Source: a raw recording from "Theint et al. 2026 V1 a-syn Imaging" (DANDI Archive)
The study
Lewy body dementias involve alpha-synuclein aggregates in cortical neurons and impaired visual perception. Thy1-jRGECO1a mice were injected in primary visual cortex (V1) with alpha-synuclein pre-formed fibrils, which seed aggregates, or a control solution, then imaged awake through a cranial window over the following months.

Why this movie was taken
It is one of many recordings of spontaneous or grating-evoked activity. This one is spontaneous: a head-fixed mouse faces a black screen, 4 months after injection; which injection is not stated. Two-photon imaging of upper-layer V1; the red indicator jRGECO1a brightens in neurons and their processes when they fire and does not report aggregates. Left: fluorescence. Right: same field, dF/F against each pixel's 30th percentile in this clip, black 0% to white +96%; faint flickering grain is photon noise. Pixels 1.1 µm, each panel about 410 µm wide. The 59.6 s excerpt has 150 frames, 0.4 s apart, each averaging four raw frames (10 Hz), so fast events are blurred. Frames were rigidly aligned; depth motion remains and bleaching is uncorrected. Contrast is fixed within this movie; orientation may be rotated or mirrored.

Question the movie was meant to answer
Which neurons and processes change in brightness without a visual stimulus, when, how often, and are any changes shared across the field?

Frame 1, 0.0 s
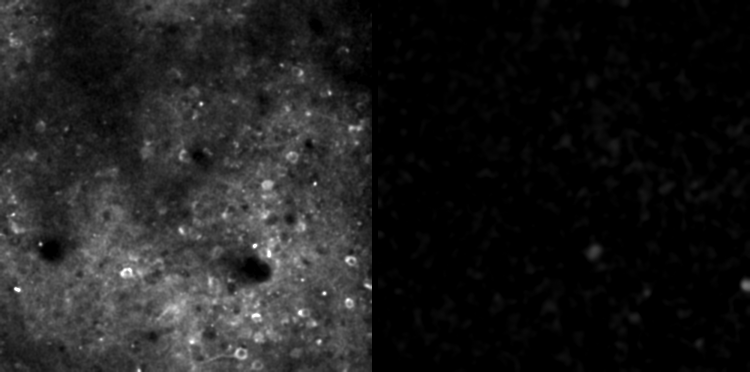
This is upper-layer primary visual cortex in an awake mouse: excitatory neurons, mostly pyramidal cells in Thy1 lines, embedded in a dense felt of dendrites and axons. When a neuron spikes, voltage-gated channels admit calcium, jRGECO1a binds it and brightens within tens of milliseconds, then dims as calcium is pumped out; in V1 of other Thy1-jRGECO1a mice half the signal is lost in about 110–180 ms [PMC6181368]. Without a stimulus, firing is driven by recurrent cortical input, arousal and movement, and in other V1 recordings it is typically sparse with occasional shared events. The experiment asks whether fibril-seeded alpha-synuclein aggregates alter this activity; nothing here shows aggregates or reveals which injection this mouse received.

Several somata appear as rings because the indicator fills cytoplasm but is kept out of the nucleus by an export signal. One rounder cell is filled throughout, probably because the focal plane grazes its cytoplasm, since nuclear filling was not seen in the published Thy1-jRGECO1a lines. Bright puncta may be processes cut in cross-section or jRGECO1a stored in lysosomes, which happens in these lines [PMC6181368]. The large dark gaps are probably blood vessels, which also shadow tissue beneath them.

The network is nearly quiet now. Most cells sit near baseline, including many that look bright, so resting brightness is not firing. Only a small structure at the field's edge and a weaker spot beside the larger vessel are elevated; the latter could be activity or vessel-related motion.

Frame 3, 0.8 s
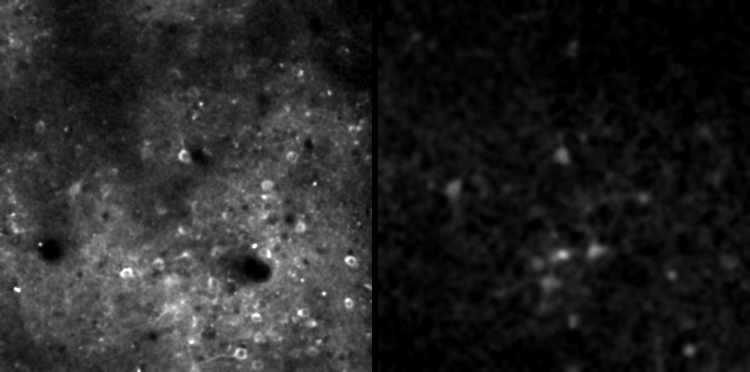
A loose group of neurons becomes active together, so the quiet seen at the start gives way to a shared event. The ring-shaped soma beside the small mid-field vessel brightens by nearly 40%, as do a cell far to its side with a short process and, up to about 65%, a cluster near the larger vessel. Most begin faintly at 0.4 s and strengthen by 0.8 s, and a rise of about 4% spreads through the surrounding felt of processes. Calcium entering during repeated spikes could build this way, and common recurrent or arousal-related input could recruit scattered cells while most of their neighbours stay near baseline.

Tissue moving in depth is a weaker alternative: sharp, inactive structures across the field keep their contrast and the tissue hardly shifts, though a small local change of focus at one soma cannot be ruled out. The structure at the field's edge fades as the others rise, so recruitment is selective. The spot beside the larger vessel dims slightly, then returns brighter and more angular, at about +50%, which makes a neuron there likely.

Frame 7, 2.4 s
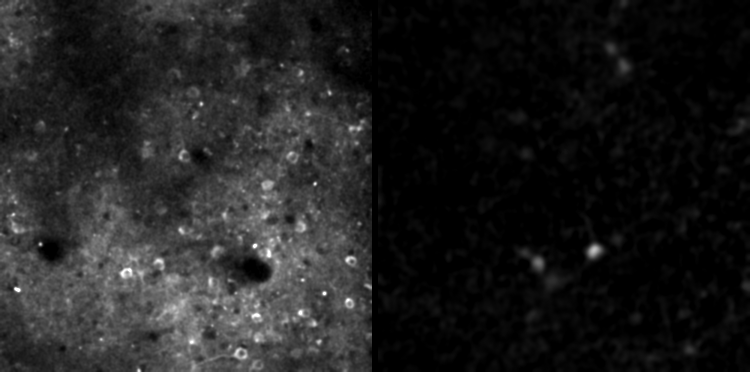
The loose group breaks up, and firing then concentrates in two neurons near the larger vessel. By 1.2 s the ring-shaped soma and the cell far to its side have lost more than half of their signal, while a broad soma in the cluster is at its strongest so far. The two neurons beside it are only moderately raised at 1.6 s, then leap together to about +90% at 2.0 s, as expected when a short burst of spikes loads soma and dendrites with calcium. The one nearer the vessel lights a thin attached process, probably a dendrite, making it a real neuron rather than vessel motion. Both were already raised at 0.8 s, so the same cells seem to be recruited again, more strongly.

By 2.4 s one has lost more than half of its signal and the cell nearer the vessel only about a third, perhaps because it fired longer. Shared input or local excitation could align them; processes lying between them do not show a synapse. Most neighbours stay quiet, which argues against focus drift here.

Other cells keep separate timing: one near the field's edge peaks at 1.2 s and fades by 2.4 s, just as two distant spots appear. Activity is now sparse and staggered rather than shared across the field.

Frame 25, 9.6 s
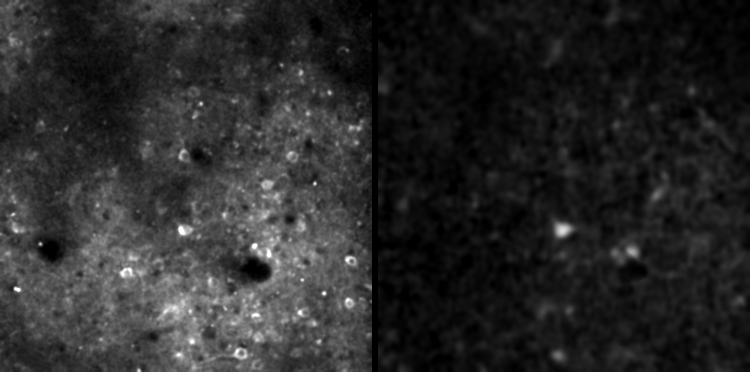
Individual neurons fire in overlapping turns, and at 9.6 s this sparse activity is joined by a weak, field-wide rise. The neuron with the thin dendrite near the larger vessel sinks to about +20% by 3.6 s. At 4.8 s its neighbour, the broad soma of the cluster, lights up with several radiating dendrites, probably as back-propagating spikes open calcium channels along them. The two are bright together at 5.2 s and again at 6.8 s, each near +50%; then the first peaks at 7.2 s with its dendrite while the neighbour fades. They start and peak at different times, so they may share some input but are not locked together.

At 9.2 s a third cell bursts to the top of the display range with radiating dendrites, having been only faintly raised at 8.4 s, while the felt of processes is still near baseline. The felt rises by about 6% only at 9.6 s, as that cell begins to fade, so the shared rise follows the burst. Arousal- or movement-linked input could drive it; in other mice V1 neuropil fluctuates coherently over at least 200 µm [PMC5519560]. Inactive bright structures keep their contrast, which makes a focus shift unlikely, though the spots hugging the vessel may still reflect its wall rather than firing.

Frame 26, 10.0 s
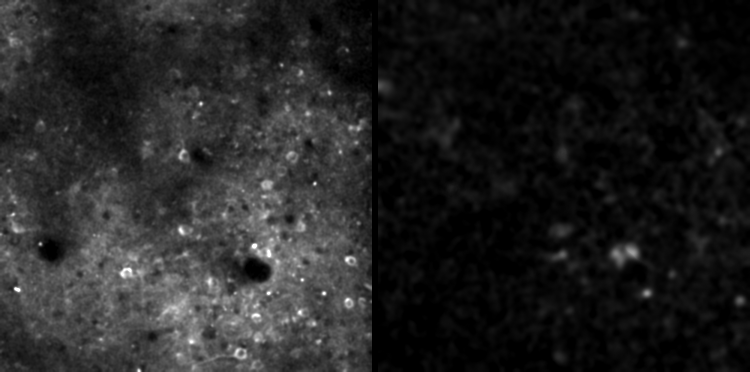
The brief shared rise subsides here: the felt of processes loses more than half of its rise across the field, and the third neuron drops from about +80% to +20% within 0.4 s. Its spiking has probably stopped, so calcium is being pumped out and unbinding from jRGECO1a. Losing most of the signal in 0.4 s is what this mouse line should do, since half-decay is about 110–180 ms in V1 of other Thy1-jRGECO1a mice [PMC6181368]. No change of focus is needed to explain it, and sharp inactive structures keep their contrast.

The structures beside the larger vessel do the opposite. The weaker of the adjacent pair strengthens to nearly match its partner, and a compact spot appears across the vessel. A simple sideways shift of the wall would tend to brighten one side and darken the other, so local firing is plausible, but a change in vessel diameter could affect both sides. A short process near the fading neuron also stays raised, though its parent cell is unclear.

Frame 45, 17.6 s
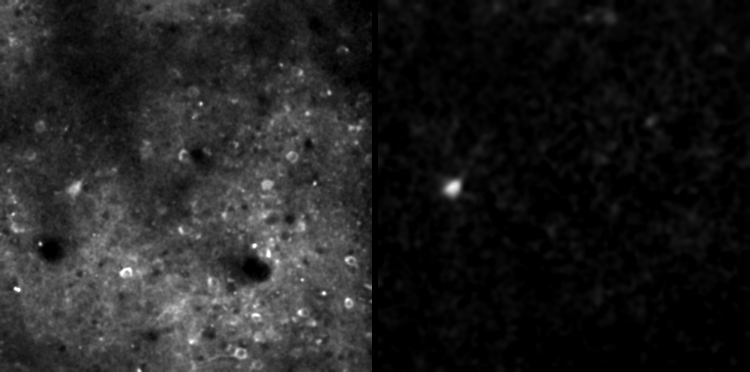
Two widely separated neurons fire together for about four seconds, the network falls almost silent, and both then fire again before only one continues. By 10.8 s the ring-shaped soma beside the small mid-field vessel and the cell far to its side reach about +90% or more, each with a process, and the felt of processes rises by 5–6% until 11.6 s. They sit where the two cells rose at 0.8 s. From 10.8 to 14.4 s the tissue jitters sideways by about half a micrometre, which it did not do before, so the mouse was probably moving. Jitter this small cannot create such large signals, but movement-linked input could drive them; in other mice running in darkness, 28% of V1 excitatory cells responded [PMC5030095].

At 12.4 s the distant cell lights several radiating dendrites, probably through back-propagating spikes, while its partner begins to dim. Both stay bright past 13.6 s, far longer than the indicator's decay, so spiking must have continued or recurred.

At 15.2 s both are silent. At 15.6 s they burst together again, with a weak rise in the felt and little jitter. Both fall by 16.4 s, while a compact mid-field soma is raised. The distant cell then fires its strongest burst at 16.8 s, filling many dendrites, and is still bright and nearly alone at 17.6 s. Shared input may align these cells, but they are not locked together.

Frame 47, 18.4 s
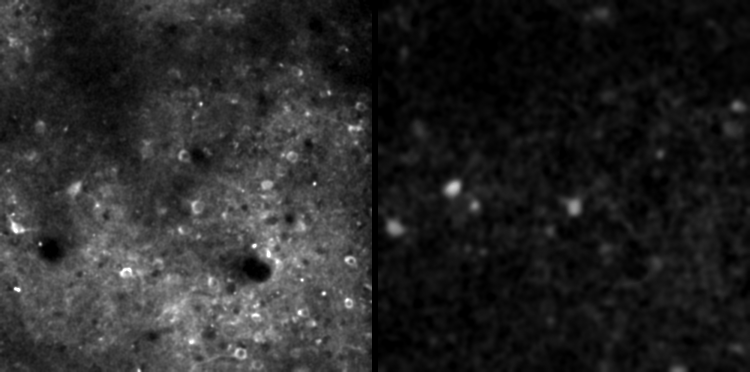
A nearly silent network switches within 0.4 s to a shared event. At 18.0 s the distant cell is almost the only active neuron, and the felt of processes is at one of its lowest levels. By 18.4 s the mid-field soma that was raised at 16.0–16.4 s and a cell at the field's edge near a vessel both reach about +50%, and a small spot beside the distant cell rises almost as much. A pair at the opposite edge brightens more weakly, and the felt rises by about 5%. Such an abrupt, scattered onset probably reflects common input producing near-synchronous bursts. The tissue is steady, so no body movement is evident, though arousal could still contribute.

The distant cell holds its level, so it was active before this event and seems not to have been boosted by it. Depth motion is unlikely to explain the event, because sharp inactive structures keep their contrast. The mid-field soma brightens with a short process and for the second time in a few seconds, which fits a real neuron firing.

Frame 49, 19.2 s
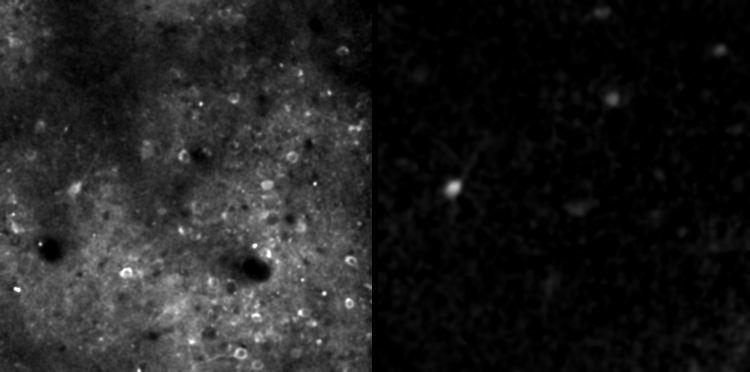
The shared event collapses within 0.4 s, leaving the distant cell as the only strongly active neuron. By 18.8 s the mid-field soma, the cell at the field's edge and the felt of processes have all lost more than half of their rise, so any common drive was brief. The distant cell stays near +70% through 19.2 s, which with this fast indicator means it keeps spiking. Its fine dendrites become visible at 19.2 s, probably through back-propagating spikes.

By 19.2 s the mid-field soma and the edge cell are close to baseline, and two other compact somata are weakly raised elsewhere. The focal plane has not visibly shifted: inactive rings and puncta keep their outlines and contrast. The change is therefore better read as one small set of cells stopping and another starting, and the brief firing of the mid-field soma at 18.4 s remains convincing.

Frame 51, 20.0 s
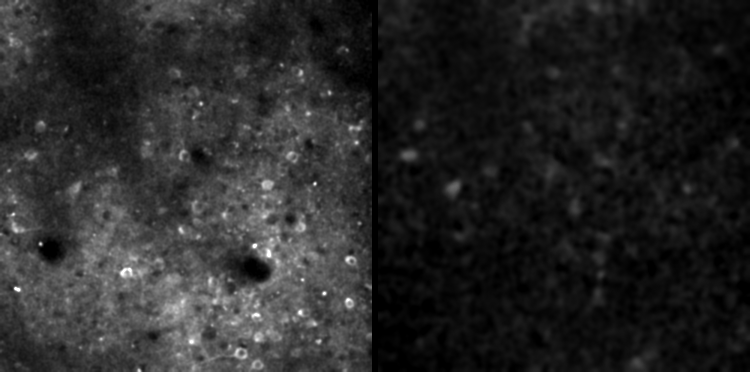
The distant cell's long bout of firing winds down, while a rise of more than 5% spreads again through the surrounding felt of processes. The cell dims slightly at 19.6 s and to about half its earlier level by 20.0 s, and its fine dendrites fade with it, as expected if spiking slows or stops and calcium is cleared from soma and dendrites.

The two somata that appeared at 19.2 s now part ways: the one nearer mid-field fades at 19.6 s while the one near the field's edge doubles, then collapses by 20.0 s. Opposite changes in two cells fit separate brief bursts.

The felt rises as the distant cell falls, so it is not simply that cell's own processes. The tissue is steady and inactive bright structures keep their contrast, so neither body movement nor refocusing is evident; common input from arousal or from other areas is a plausible drive.

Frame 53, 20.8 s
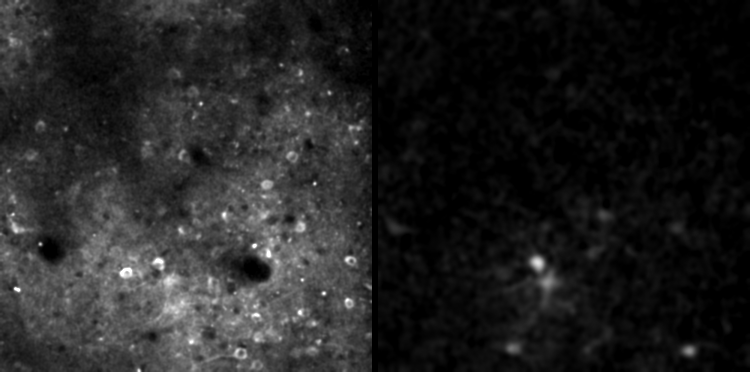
The network passes through a scattered rise at 20.4 s, then its activity narrows to a strong local event between the two larger vessels. At 20.4 s a soma there brightens sharply, along with a cell at the edge near the smaller vessel, one at the lower margin and several spots beside the larger vessel. By 20.8 s most have fallen back, as has the felt of processes, but the central soma is brighter, and the haze beside it has resolved into a hub with radiating processes.

Both are familiar cells. The central soma sits where one of the pair burst at 2.0 s, and the hub sits exactly on the neuron that lit up with radiating dendrites at 4.8 s. Each has fired without the other, so they are two neighbouring neurons about 24 µm apart rather than one cell and its dendrite. The hub's lag suggests it fired slightly later, although its earlier haze could be calcium building in dendrites.

Inactive rings keep their outlines, which favours real firing here. Shared local input could recruit the neighbours together, but one overlap does not show that they are connected.

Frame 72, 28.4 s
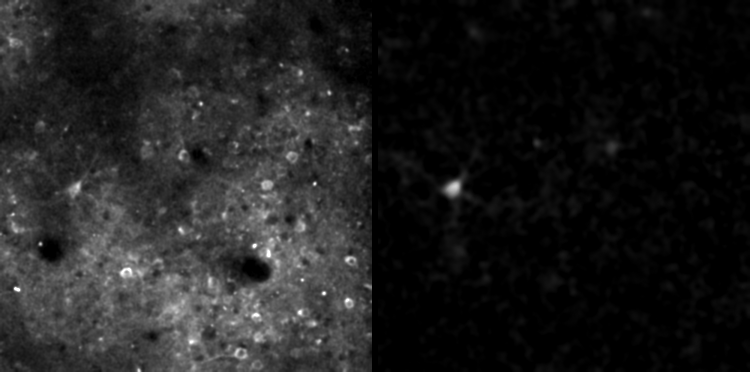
Firing passes back to the distant cell near the smaller vessel, which fires repeated bursts for about seven seconds while most of the network remains sparse. It is near baseline at 21.2 s, reaches the top of the display range at 22.4 s with a thin dendrite, and then rises and falls: about +67% at 23.6 s, +20% at 24.4 s, +59% at 25.2 s, near baseline at 26.4 s and at the top again at 26.8 s. This indicator loses half its signal in a fraction of a second, so each rebound needs new spikes. By 28.4 s another burst has lit the soma and several dendrites, as expected if spikes back-propagate. Neighbouring rings stay largely steady, so this is firing rather than focus drift.

Other cells contribute briefly: several structures near the larger vessel and an elongated process at 22.0 s, the ring-shaped soma weakly at 23.6 s, then a compact, distant source at 24.8 s that is gone by 26.0 s. The central soma drops by 21.6 s and rebounds at 22.0 s, while its neighbouring hub stays weak. This supports two separate neurons with their own timing.

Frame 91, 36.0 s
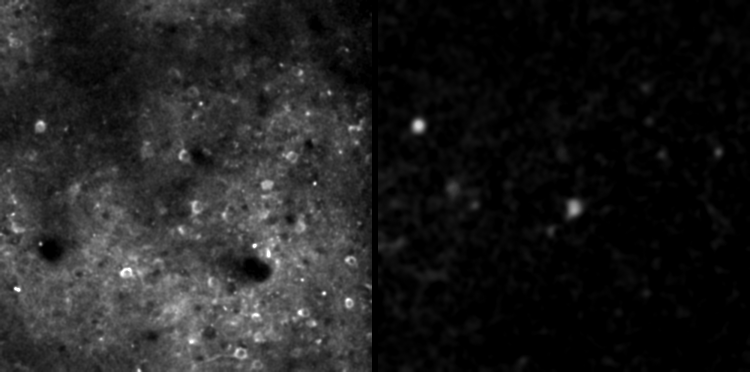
The distant cell's bursts end in joint firing with its old partner, then the network falls almost silent before two others become active. At 28.8 s the distant cell is at the top of the display range with long dendrites, and the ring-shaped soma against the small mid-field vessel is already strongly raised with one process, probably its apical dendrite. By 29.6 s the two are equally bright, and the ring then peaks at 30.0 s, later than its partner. The tissue jitters sideways at 30.0–30.4 s, so brief movement may accompany the end of this bout. By 30.8 s the distant cell is near baseline, while the ring fades slowly until about 31.6 s.

At 31.6 s a weak, uneven rise spreads through the felt with several scattered somata, the strongest near +60%, perhaps from common input. It has largely gone by 33.6 s.

At 35.6 s a rounded cell near the edge flashes to the top of the display range with a process, and the mid-field soma rises with it. Both are still strong at 36.0 s, with the distant cell faintly raised. The edge cell's dim outline was visible beforehand and neighbouring rings hold steady, favouring firing over refocusing. Shared input could align the pair, but one coincidence cannot establish that.

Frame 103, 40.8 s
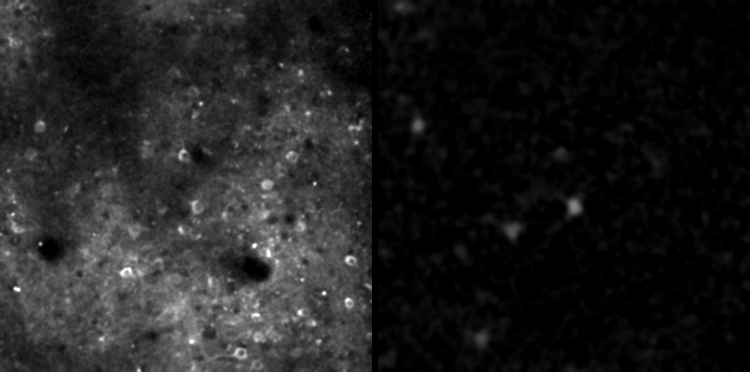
Two pairs of neurons trade places, and the pair active at 36.0 s comes back at 40.8 s. The edge cell and mid-field soma drop almost to baseline by 36.8 s, leaving weak, scattered signals and a slightly raised felt until 38.4 s, with a moderate flicker of the ring-shaped soma at 37.6 s and the distant cell at 38.0 s. At 39.2 s these two, the pair that fired together at 10.8 and 28.8 s, are equally bright at about +75%, each with a thin dendrite, probably filled by back-propagating spikes. The distant cell fades by 40.0 s; the ring stays bright until then, so it kept spiking, and is near baseline by 40.8 s. The tissue is steady here, so the pair can fire together without evident movement. A compact spot beside the distant cell peaks at 40.0 s, as the distant cell fades, so it is probably a separate small cell or process.

The edge cell and mid-field soma then return together, more weakly, with a third soma. Repetition makes shared input more plausible than one coincidence did. Inactive rings keep their outlines and contrast, so a recurring focus shift is unlikely.

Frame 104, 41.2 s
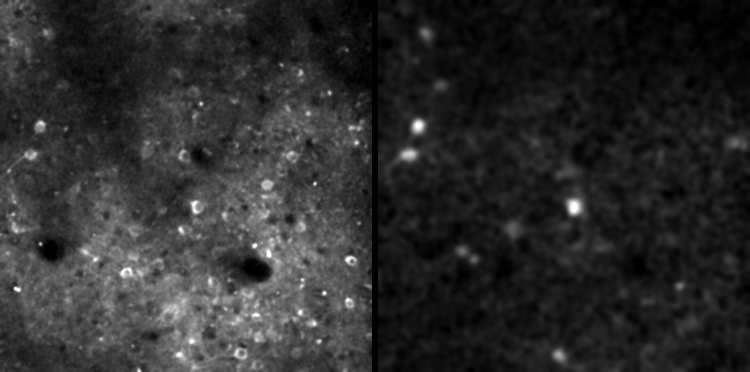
The recurring pair escalates into a wider shared event, the strongest rise of the felt so far. The edge cell and mid-field soma, moderately raised at 40.8 s, reach about +85% and the top of the range by 41.2 s, probably because a renewed or stronger burst adds calcium before the earlier load has cleared. A second neuron beside the edge cell joins them at about +75%, with a thin process that is probably its dendrite. The felt of processes rises by about 8% across more than nine tenths of the field, and weaker spots appear near a vessel and at the lower margin, as arousal-linked or other common input could produce. The third soma strengthens slightly too, so the cells recruited at 40.8 s all take part, but most somata do not.

Sharp inactive structures keep or slightly gain contrast rather than blurring, and they do not brighten in full proportion to the felt. That argues against both a focus shift and a general change in image brightness, so the rise is probably calcium in processes. The pair's joint strengthening supports shared input, but does not show that the cells are connected.

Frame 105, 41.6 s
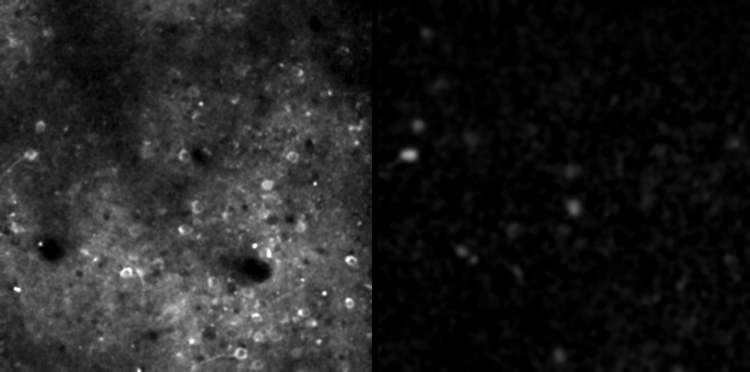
The shared event ends within 0.4 s, and its members drop out unequally. The edge cell and mid-field soma lose about two thirds of their signal, probably because their bursts stopped and calcium is being pumped out. The neuron beside the edge cell loses only a fifth and keeps its thin process, so it probably fired later or longer. Common input could have started these cells together without setting how long each one fired.

The felt of processes falls from about +8% to +1.5% across the field, so any shared drive was brief. This pace fits the 110–180 ms half-decay measured in V1 of other Thy1-jRGECO1a mice [PMC6181368], so no refocusing is needed, and sharp inactive structures keep their contrast. The edge cell remains visible as a dimmer ring, which also favours a real fall in calcium there.

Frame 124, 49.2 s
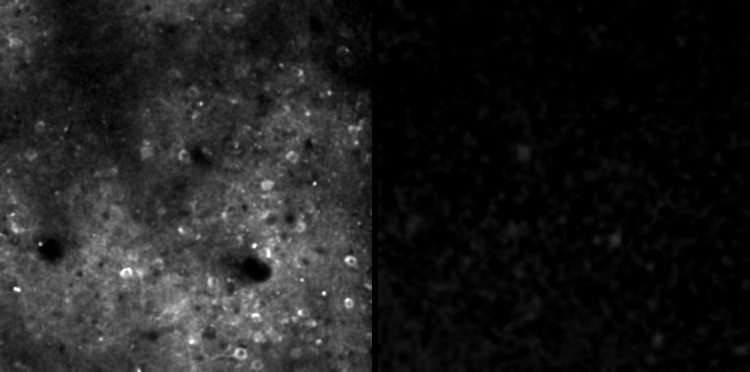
The network settles after the shared event into brief, scattered activity, and the last few seconds are nearly silent. By 42.8 s the edge cell, its neighbour and the mid-field soma are near baseline, so their calcium has cleared and none keeps firing strongly. At 43.2 s the cell at the field's edge near the smaller vessel, also active at 18.4 and 20.4 s, brightens to nearly +60%, dips, and is raised again at 44.0 s, probably through two short bursts. It is near baseline by 45.6 s, and a very faint signal returns there at 48.0 s.

Two adjacent spots on the inner side of that vessel were both raised at 41.6 s. One peaks at 42.4 s and lasts to 44.0 s, the other is raised alone at 46.4–46.8 s, so they are probably separate cells or processes.

At 46.0 s the felt rises by about 3% and a cell near the lower edge reaches +60%; the distant cell and the ring-shaped soma flicker together, the ring reaching +45% at 46.4 s. From 46.8 to 49.2 s there is almost nothing, and no soma is clearly raised at 49.2 s. Bright rings keep their outlines and resting brightness has not declined, so neither lost focus nor bleaching explains this quiet.

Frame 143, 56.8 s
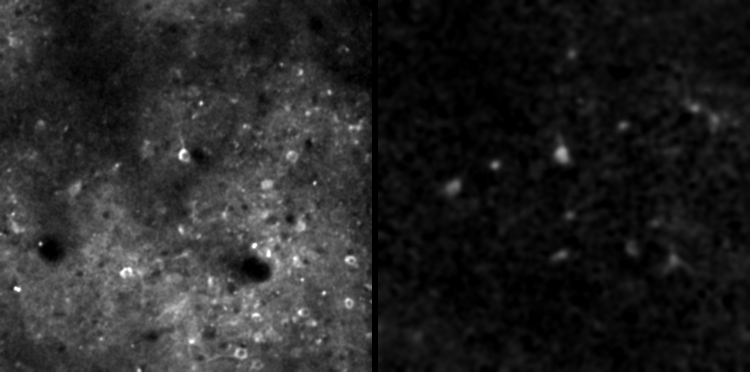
The network stays sparse, with different small groups active in turn, until a wider shared event by 56.8 s recruits a familiar pair. The ring-shaped soma against the mid-field vessel and the distant cell rise weakly together at 50.4 s, and at 50.8 s the ring reaches about +60% with its process, its partner only about +25%. Both are then quiet, rise again at 56.4 s and by 56.8 s stand near +55% and +37%. The ring's attached process is probably a dendrite invaded by back-propagating spikes. Repeated pairing makes shared input more plausible, though the distant cell has also fired for seconds without its partner.

Other groups keep different timing: at 52.0 s a brief event raises the felt by about 4% and lights several compact sources and an elongated process, then two neighbouring spots are active at 54.0–54.4 s, one of them the mid-field soma, and two edge spots at 55.6 s, gone by 56.8 s.

The felt also rises by about 4% at 56.8 s. The tissue gives a sideways jolt at 56.0 s, just before the pair starts, so the mouse probably moved and movement-linked input could drive this event. The ring's outline was visible throughout, so its brightening is the most convincing as firing.

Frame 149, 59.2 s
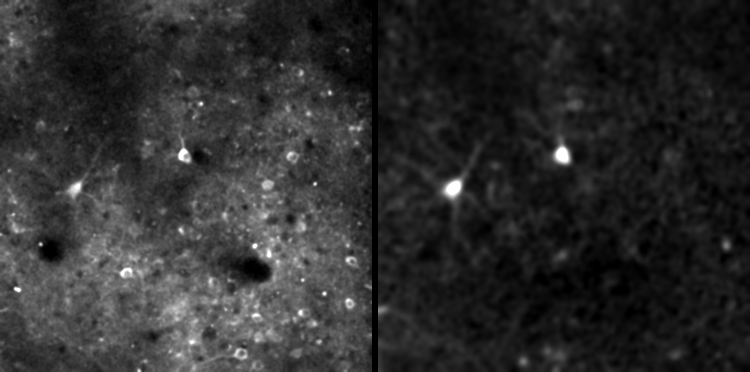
The familiar pair separates, then fires together as strongly as it has in the clip. The ring-shaped soma against the mid-field vessel strengthens to about +75% at 57.2 s but falls to about +23% by 58.0 s, while the distant cell keeps brightening and lights several dendrites at 57.6 s, probably through back-propagating spikes. From 58.4 s the ring rebounds with its process, and by 58.8 s both somata reach the top of the display range, so any further calcium rise is hidden.

The felt of processes, lowest around 57.6 s, rises with this second phase to about +8% at 59.2 s, matching the event at 41.2 s. The tissue jitters sideways through 58.8–59.2 s, as it did during the pair's long joint bout at 10.8–14.4 s, so movement-linked or arousal-linked input is a good candidate for the common drive, with each cell's own excitability setting how long it fires. Other recruits are briefer: a cell beyond the larger vessel flashes with its processes at 57.2 s and again, more weakly, at 58.4 s, and the third soma of the 40.8 s event reappears at 58.8 s. Jitter may add to the felt's rise, but the pair's outlines and many neighbouring rings persist, favouring firing.

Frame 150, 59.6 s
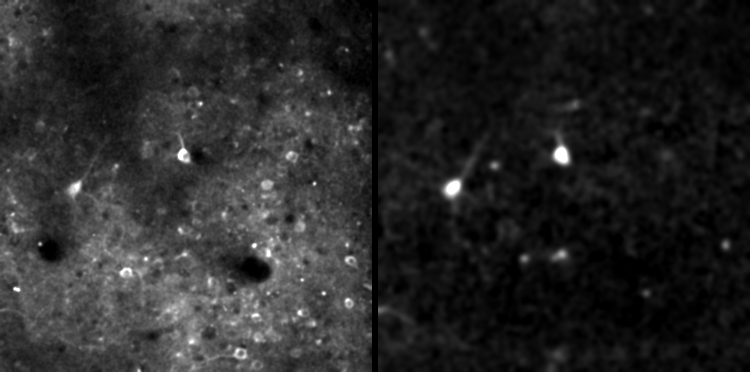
The felt of processes starts to fall while the familiar pair stays at the top of the display range, so the shared part of this event is fading before its two strongest members do. It drops from about +8% to +5% within 0.4 s, still well above baseline. Both cells are probably still spiking, because their dendrites remain lit: the distant cell's main dendrite and the ring-shaped soma's process keep nearly all of their signal, and only the distant cell's finer side dendrites dim a little. Saturation hides any early decline in the somata.

Three compact sources strengthen as the felt falls, one near the distant cell and two between the vessels. They could be small cells or processes firing late. The tissue is still jittering sideways, so small shifts may contribute to these weaker changes.

The clip ends with the pattern it has shown throughout: sparse firing in changing small groups, some recurring, with brief, weak field-wide rises. Several of those rises came while the tissue was steady, but this last one, like that at 10.8–11.6 s, came with signs that the mouse was moving.

